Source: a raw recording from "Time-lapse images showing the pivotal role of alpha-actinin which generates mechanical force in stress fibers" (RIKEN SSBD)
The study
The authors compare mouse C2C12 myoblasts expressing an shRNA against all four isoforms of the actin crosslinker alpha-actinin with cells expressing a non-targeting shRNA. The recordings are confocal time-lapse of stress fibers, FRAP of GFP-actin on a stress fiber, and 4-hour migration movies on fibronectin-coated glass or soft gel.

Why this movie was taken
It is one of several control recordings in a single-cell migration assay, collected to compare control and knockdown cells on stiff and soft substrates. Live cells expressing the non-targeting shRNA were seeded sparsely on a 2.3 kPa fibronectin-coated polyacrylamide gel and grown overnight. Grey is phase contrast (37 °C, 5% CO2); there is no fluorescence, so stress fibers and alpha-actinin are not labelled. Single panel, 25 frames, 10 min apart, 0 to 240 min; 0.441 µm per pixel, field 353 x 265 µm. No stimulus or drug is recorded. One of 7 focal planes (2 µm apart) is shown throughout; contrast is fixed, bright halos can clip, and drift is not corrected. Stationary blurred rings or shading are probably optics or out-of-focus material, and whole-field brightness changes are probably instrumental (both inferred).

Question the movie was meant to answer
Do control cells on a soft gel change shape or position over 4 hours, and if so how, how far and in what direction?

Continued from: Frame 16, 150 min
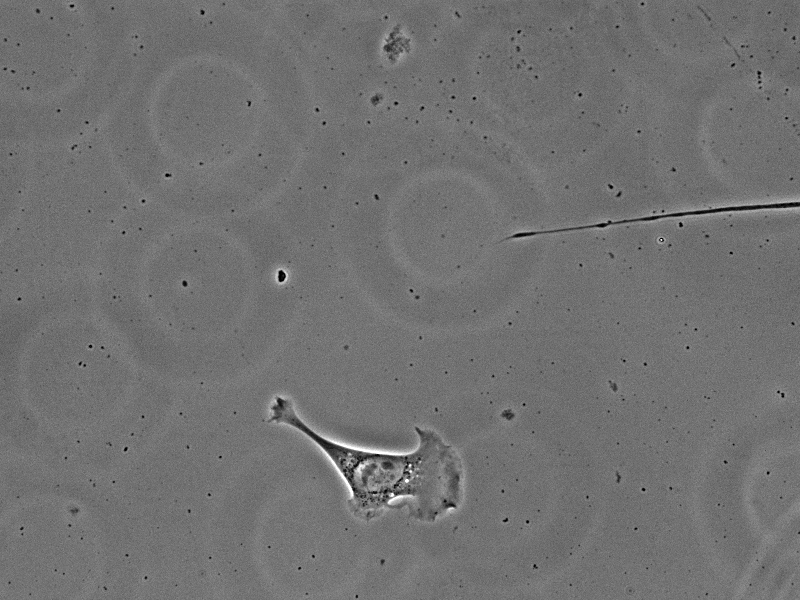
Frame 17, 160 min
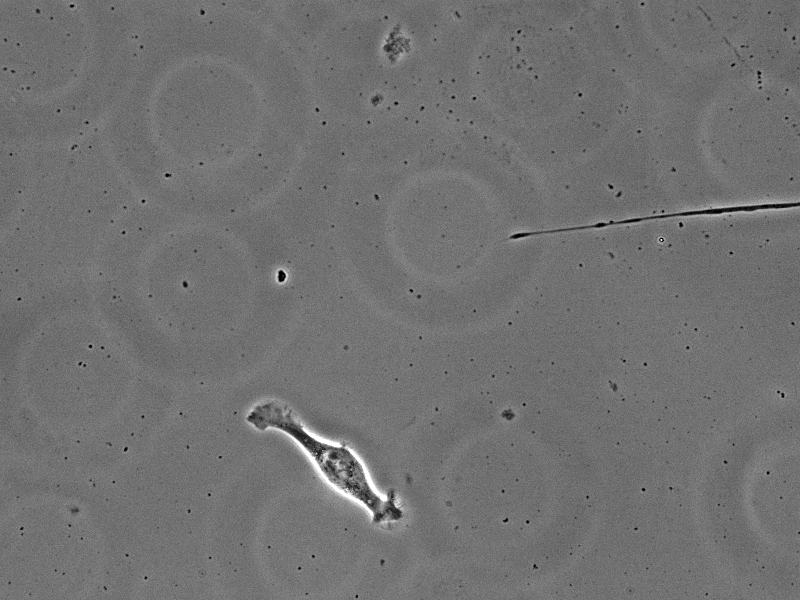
The myoblast reverses polarity again: its broad front collapses and the held tail becomes the more protrusive pole, so the smoother lamella I called better anchored at 150 min was not lasting. The roughly 40 µm sheet shrinks to a dark, spiky cap less than 20 µm wide, and that end withdraws about 30 µm. The side fan beneath the nucleus also disappears. Adhesions there probably failed under actomyosin tension, and a faint strand at the sheet's former corner looks like a retraction fibre.

The old tail tip advances about 10 µm into a ruffled lobe over 20 µm long, as expected of renewed Arp2/3-driven assembly. The stalk behind it thickens and refills with granules as the nucleus moves about 20 µm toward it, undoing its recent forward gain. Straighter, strongly haloed flanks and a slimmer nucleus suggest a thicker, laterally squeezed body. Which pole changed first is unresolved. The neighbouring process withdraws only a few micrometres.

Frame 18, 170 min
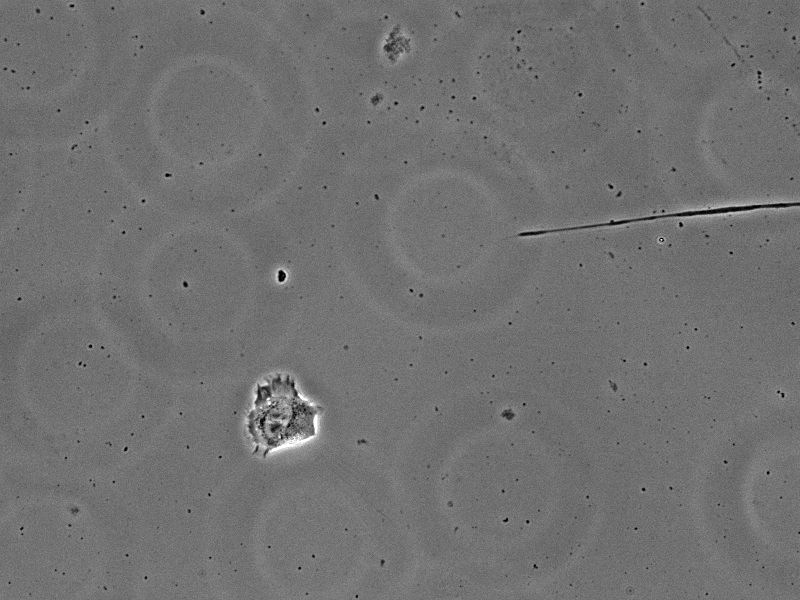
The myoblast lets go of its former front and recoils into a compact cell at the opposite pole, converting the 160-min reversal into whole-body travel. The spiky cap is gone: the new rear edge lies about 50 µm from it, and length falls from about 80 to roughly 40 µm. The ruffled pole's outer end hardly moved, so it probably served as the anchor while remaining cap adhesions failed and actomyosin drew the body in. No connecting thread is visible. A small dark fragment where the body's flank used to be is probably drifting debris rather than shed cytoplasm, since a blurred object of similar size lay just beyond the cap at 160 min.

The nucleus moves about 35 µm, its largest step yet, and is broader with clear nucleoli, suggesting eased squeezing. Ahead of it, the sheet spreads about 12 µm sideways, with dark, finger-like ribs that could be actin-rich spikes or folded ruffles. Short, concave haloed edges mark the new rear. Protrusion therefore contributes less to this step than rear release. The neighbouring process withdraws about 4 µm.

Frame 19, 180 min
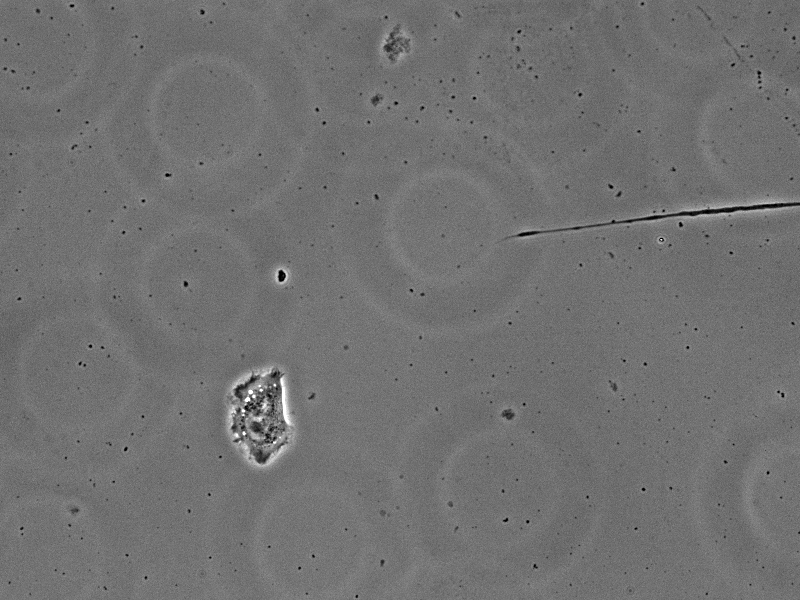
The myoblast continues the travel begun at 170 min, now as a smaller, compact step with no long tail to release. Its rear corner draws in about 12 µm, the nucleus moves about 6–7 µm, and the opposite side spreads about 8 µm. Rear contraction and protrusion therefore contribute more evenly than in the recoil. The retreating side becomes a straight to concave, haloed flank about 20 µm long, probably actomyosin spanning remaining edge adhesions.

Protrusion is poorly focused. The finger-like ribs give way to a dark, folded rim, favouring ruffles over stable actin spikes, while a dark, pointed projection forms at the end beyond the nucleus, a possible second protrusion site. The cell lengthens slightly, to about 43 µm. Numerous bright vacuoles, mostly 2–3 µm or smaller, appear behind the ruffles, suggesting renewed macropinocytosis.

The dark fragment has moved nearly 30 µm along the same straight path it followed from 160 min, so it is debris drifting past and not a piece of this cell. The neighbouring process sends its terminal thread out again by several micrometres.

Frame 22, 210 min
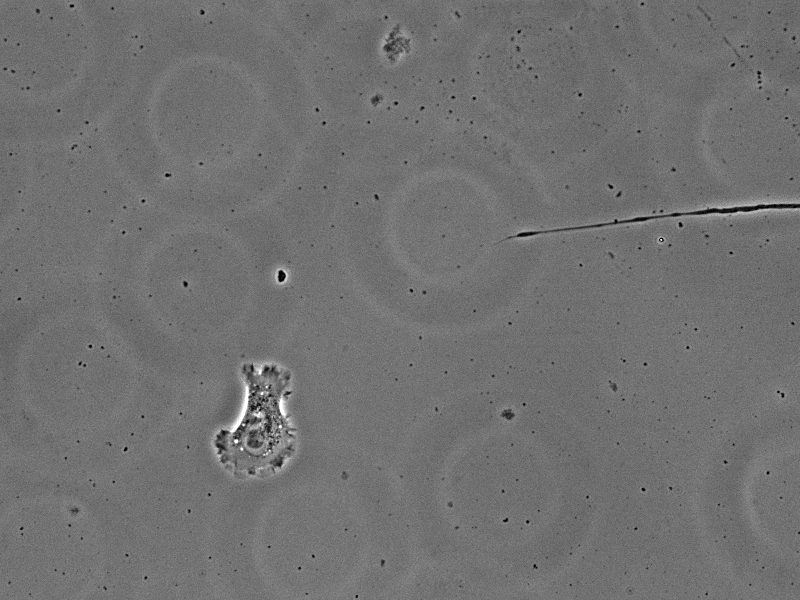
The myoblast slows and becomes bipolar again, spreading at both ends of its long axis instead of continuing sideways. The pointed projection beyond the nucleus broadens into a thin lamella about 30 µm wide by 190 min and 36 µm by 200 min, supporting the second protrusion site suggested at 180 min. Its outer edge gains only about 5–6 µm, and the nucleus follows by 6–7 µm over 30 minutes. The opposite end first narrows and pushes out a few micrometres, then opens by 200 min into a spiky fan that is about 21 µm wide at 210 min, without further advance.

The previously spreading side extends about 6 µm by 190 min, then splits into small ruffled lobes. By 210 min only the lower lobe remains, and a concave, haloed flank spans from it to the opposite fan. Side adhesions probably failed, leaving actomyosin tension between end adhesions.

The nucleus and nucleoli stay distinct, and granules remain behind the nuclear-end lamella, as expected in a flattened body. Bright vacuoles persist around the nucleus and become no fewer, so uptake may be continuing, or macropinosomes are not clearing quickly. The neighbouring process barely changes.

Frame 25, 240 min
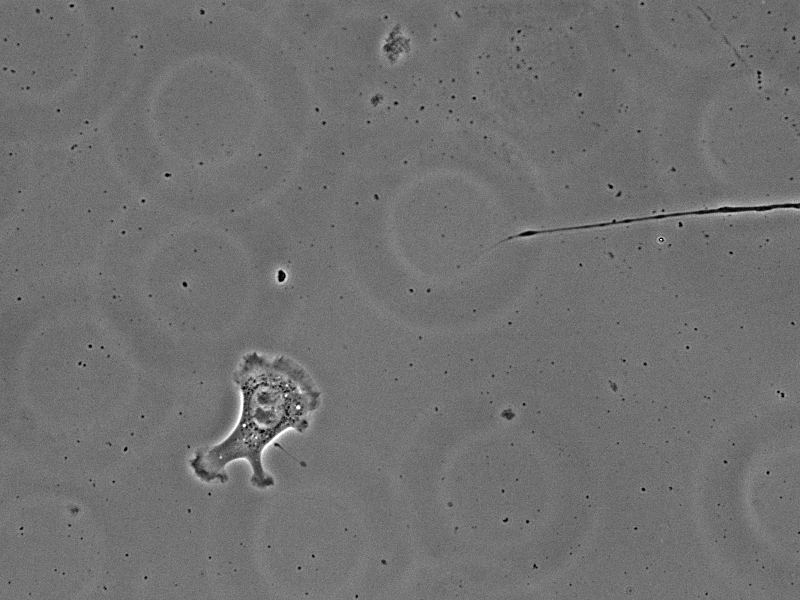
The myoblast repolarizes away from its nuclear-end lamella: the opposite fan becomes the main front and the nucleus moves toward it at an increasing pace, about 13 µm in all. This fan widens from about 21 to 36–40 µm, spreading about 12 µm sideways but only about 4 µm forward, as expected of broad Arp2/3-driven assembly.

The nuclear-end lamella first advances slightly, notches at 230 min, then collapses by 240 min into two organelle-poor stalks with dark ends. One ends in a ruffled fan that reaches about 11 µm farther outward, so this pole still protrudes. Margins between surviving adhesions probably failed and were drawn into the concave, haloed flanks by actomyosin. The nucleus broadens, suggesting eased squeezing.

A blurred particle beside the cell moves about 18 µm toward it and ends on a 15 µm thread. This might be a pulled cell tether, but a short tail was already present at 230 min, while the particle was still several micrometres clear of the margin, so debris with its own strand is as likely. The neighbouring process extends a faint terminal thread about 10 µm.

Over four hours this control cell has moved and reshaped continually, but with repeated reversals and no lasting front.

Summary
This control myoblast crawls by extending thin, ruffling lamellae, probably Arp2/3-driven, from competing ends while actomyosin probably tensions the flanks. Adhesions probably decide which end holds; none of these molecules is labelled. The wedge-shaped cell became bipolar by 10 min and stretched to about 125 µm at 60 min. One lamella then collapsed, and that end recoiled at 80 min, carrying the nucleus about 25 µm. The remnant reopened by 90 min and became the front at 100 min. The opposite tail released at 110 min, and the cell travelled and elongated until 150 min. Polarity flipped at 160 min, and another release at 170 min gave the largest nuclear step, about 35 µm, leaving a compact cell about 40 µm long. From 180 to 210 min it slowed and became bipolar again; by 240 min a new broad front opposed two stalks. Protrusion thus set up competing poles, whereas apparent loss of grip at one pole accompanied most of the largest displacements. Transient protrusions with abrupt trailing-edge retractions are typical of fibroblasts (PMC10881163).

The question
For this cell the answer is clear: it changes both shape and position. Length varies from about 40 µm (170 min) to 125 µm (60 min), or about 135 µm at 70 min if the spikes left by the collapsed fan are counted, and the form from wedge to dumbbell to compact. Summed nuclear steps reach roughly 230 µm, but the nucleus ends only about 20 µm from its start, having been almost 70 µm away at 150 min. Motion reverses clearly around 60, 100 and 160 min, and more weakly after 210 min, so no direction lasts. Frames at 0, 60, 100, 150, 160 and 240 min show this; fixed particles stay in place to within about 0.2 µm, which rules out drift. The starting nucleus is indistinct, making distances approximate. The movie only partly addresses control cells generally: one whole cell, no knockdown or glass comparison.

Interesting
1. The cell's long axis stays within about 10° from 50 to 100 min although its front reverses twice. It then swings by 20–40° during the 120–150 min run and comes back to within about 20° at the 160-min reversal. Microtubules, surviving adhesions or the cell's own matrix trail might store an axis for an hour without fixing a front. Moderate confidence in the pattern, low in the cause. Test: track many cells with labelled paxillin and microtubules, and add low-dose nocodazole.

2. Bright vacuoles appear behind ruffling lamellae (10, 90, 120–130 and 180 min) and some move toward the nucleus; after 180 min they persist. They are probably macropinosomes, perhaps removing membrane as lamellae collapse. Moderate confidence: they are scarcest when the body is drawn thin (60–70 and 160 min), so cell thickness and focus may affect visibility. Test: fluorescent dextran uptake with a membrane marker, with and without EIPA.

3. The neighbouring process, fairly smooth at first, gains a dark swelling behind its tip from about 100 min that lasts to the end, and another along the shaft that comes and goes between about 110 and 160 min. A speck on the shaft moves about 14 µm toward the tip by 120 min, then about 5 µm back, so the surface or shaft may slide lengthwise. The swellings might be transported cytoplasm or tension-driven beading. Confident in the swellings and the shift, unsure of the cause. Test: faster imaging of mitochondria and microtubules, with a wider field to find the cell body, and acute myosin inhibition.

